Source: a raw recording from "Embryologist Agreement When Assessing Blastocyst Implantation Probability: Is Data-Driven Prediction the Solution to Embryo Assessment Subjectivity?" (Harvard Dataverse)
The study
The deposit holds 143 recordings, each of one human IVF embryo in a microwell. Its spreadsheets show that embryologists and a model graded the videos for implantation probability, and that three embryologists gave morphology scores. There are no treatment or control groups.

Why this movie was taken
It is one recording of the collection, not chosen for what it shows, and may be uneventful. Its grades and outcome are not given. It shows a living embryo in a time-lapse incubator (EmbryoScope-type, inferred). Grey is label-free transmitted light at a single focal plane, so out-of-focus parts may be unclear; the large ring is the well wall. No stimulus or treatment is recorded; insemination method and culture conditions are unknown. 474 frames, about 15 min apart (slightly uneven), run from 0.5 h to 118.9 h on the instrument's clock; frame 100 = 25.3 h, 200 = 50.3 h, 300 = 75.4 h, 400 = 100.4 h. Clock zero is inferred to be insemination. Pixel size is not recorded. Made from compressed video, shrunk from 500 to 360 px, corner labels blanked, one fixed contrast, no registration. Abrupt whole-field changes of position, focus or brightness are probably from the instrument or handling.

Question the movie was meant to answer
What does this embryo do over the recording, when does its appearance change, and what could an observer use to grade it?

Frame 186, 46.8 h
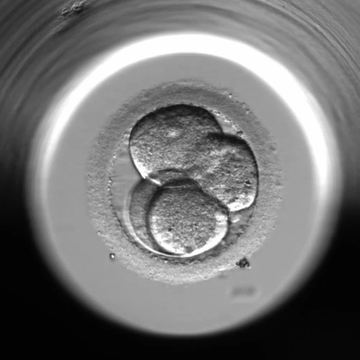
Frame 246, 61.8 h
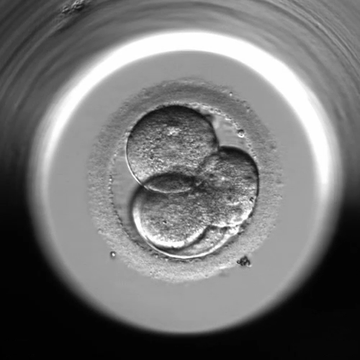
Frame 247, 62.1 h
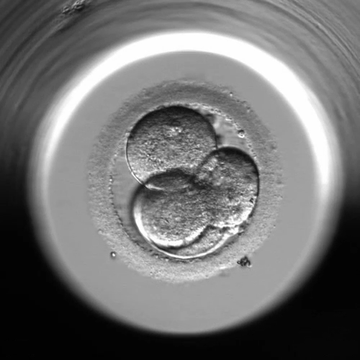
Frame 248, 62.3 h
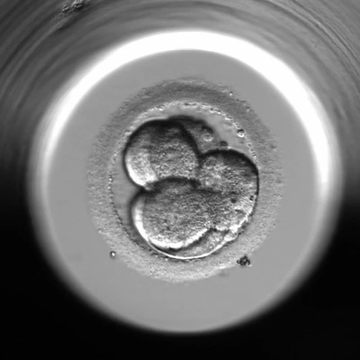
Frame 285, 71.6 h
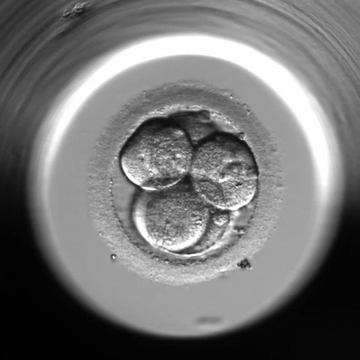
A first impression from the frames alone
One of four near-synchronous blastomeres cycles about twice as fast as the rest, including its own sister. Four cells arise within about half an hour (46.1 to 46.8 h). Only the upper one divides at 62.1 to 62.3 h; the overlying cell waits to about 73.6 h, the third visible cell to about 77.6 h, and the deepest cell probably divides in the same late window. The split falls between sisters, so zygote-wide lateness or culture conditions alone do not explain it. Inference: unequal mis-segregation, replication stress, cytoplasmic inheritance or genome activation in single cells. Asynchronous cleavage is known; a sister-level split followed by recovery of all the slow cells, with the embryo still reaching probable cavitation, is the part worth study.

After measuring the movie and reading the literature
One early embryo cell divided far before others
In one human IVF embryo, one of four cells born half an hour apart divided again after about 15.5 hours while at least two others, and probably also its out-of-focus sister, took about 27 to 31 hours, an uneven pace that time-lapse studies already describe and link to poorer blastocyst formation.

What could not be tested comes first. The claim that even sisters split depends on one deep, out-of-focus cell. Other focal planes would settle it and are not in the file; a local change test on that cell's exposed rim was too weak to settle it and its largest value between frames 200 and 292 falls at frame 248, the moment its sister divides (2.6 MAD). Two neighbours that did not divide also jump at that frame (3.6 and 3.9), so it may be a jolt passed through the embryo.

What is seen is one embryo. The right two-cell blastomere cleaves at frame 184 (46.3 h) and the left at frame 186 (46.8 h). The upper daughter of the left cell divides at frame 248 (62.3 h), a 15.5 h cycle. No other division is seen for 11 hours. The two lower cells then turn over in one burst at frames 293-298 (73.6-74.9 h) and the right-hand cell divides at frame 309 (77.6 h). Cycles are about 27-29 h and 31 h for the two daughters of the right cell. The deep sister probably takes 27-28 h: its outer membrane is followed across frame 248 to frame 292, and an eight-cell count near frame 330, two cells blurred, needs both lower cells to have divided. I put an earlier hidden division at about 15%.

The title needs turning round: the 'fast' cell keeps ordinary time and the others are slow. In published human lineages 14 of 16 class means for this cycle lie between 14.2 and 18.6 h, the slowest group averages 21-26 h, and unequal sister cycles are described as shaping cleavage (PMC5081708). The 5-to-8-cell interval here, 15.3 h, falls in the middle half of the poorer-outcome embryos among 3,354 (PMC4294863). A grader could use that directly.

In the three other embryos opened, at least three of four cells divided within about 2-3 h: four of four in one, three of four in two, whose last division I could not resolve.

No cause is tested. Mis-segregation, replication stress, inheritance and genome activation all remain possible and none can be read from label-free images. Resizing, compression or splicing could not have produced daughters that persist; brightness is steady and shifts are half a pixel or less. A single focal plane could, however, have hidden the deep sister's division. The record does not mention the event and its paper could not be opened. This is a clear case of a known kind.

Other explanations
1. A2 divided out of focus before 73.6 h (most simply near 62 h), so the split is between lineages A and B and not between sisters. For: one focal plane; 2.6 MAD step at 248; reshaping at 258-270; weak detector. Against: membrane continuous across 248; both non-dividing B cells jump more at 248; burst at 293-298 and the eight-cell count. About 0.15. Needs other focal planes, not available.

2. Chromosome mis-segregation, replication stress or checkpoint delay in the slow cells. No DNA, chromosome or damage readout: untested. Longer cc3 accompanies aneuploidy in PMC12477988, but its printed s3 medians contradict its own text. Cannot tell, about 0.3, compatible with the main reading.

3. Unequal cytoplasmic inheritance, or genome activation cell by cell. PMC5081708 proposes unequal doses of determinants. Untested. Cannot tell, about 0.3.

4. Mitosis without cytokinesis in slow cells near 61-63 h. For: B1/B2 outlines soften, local steps 3.6-3.9 MAD at 241 and 248. Against: coincides with a small displacement of the well. No nuclear count possible. About 0.05.

5. Splice, focus or display artefact. Against: stable brightness, shifts of half a pixel or less, daughters persist. Below 0.02.

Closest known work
PMC5081708 (opened): nearest. Genealogies of 68 human embryos with per-blastomere cycles. Same: unequal sister third cycles and slow groups. Differs: group means only; no single embryo with a sister gap near 12 h. What is left as new is only the size of that gap in one embryo, and it rests on A2.

PMC4294863 (opened): 3,354 embryos; t8-t5 and cleavage synchrony predict blastocyst formation. Same trait; no sister lineages.

PMC11151110 (opened): bigger two-cell blastomere divides first; cites Junyent 2024 (not opened) that its daughters also tend to lead. Here the leader comes from the second two-cell divider, one exception to a tendency.

PMC12477988 (opened): cc3 and s3 against ploidy, low predictive value, s3 figures inconsistent with its text.

PMC4074839 (not opened): abstract only, kinetic and cleavage anomalies.

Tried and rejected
A RANSAC circle fit to the deep cell's arc failed: it locked onto the zona, radii 29-72 px. The line tracker lost one line near 265 and means nothing after 293. A local change test in A2's exposed crescent, added on re-check, is only weakly useful: it sees 294-295 but barely sees A2's own birth, and its top value between 200 and 292 falls at 248. The whole-frame detector missed OITB_401's division at 194-196. Cell-volume bookkeeping for the lower daughters was ambiguous. A search for a checkpoint or genome-activation cause returned nothing relevant. Correction to my first version: OITB_401 and MCIS_1390 have three of four divisions timed, not a full count.

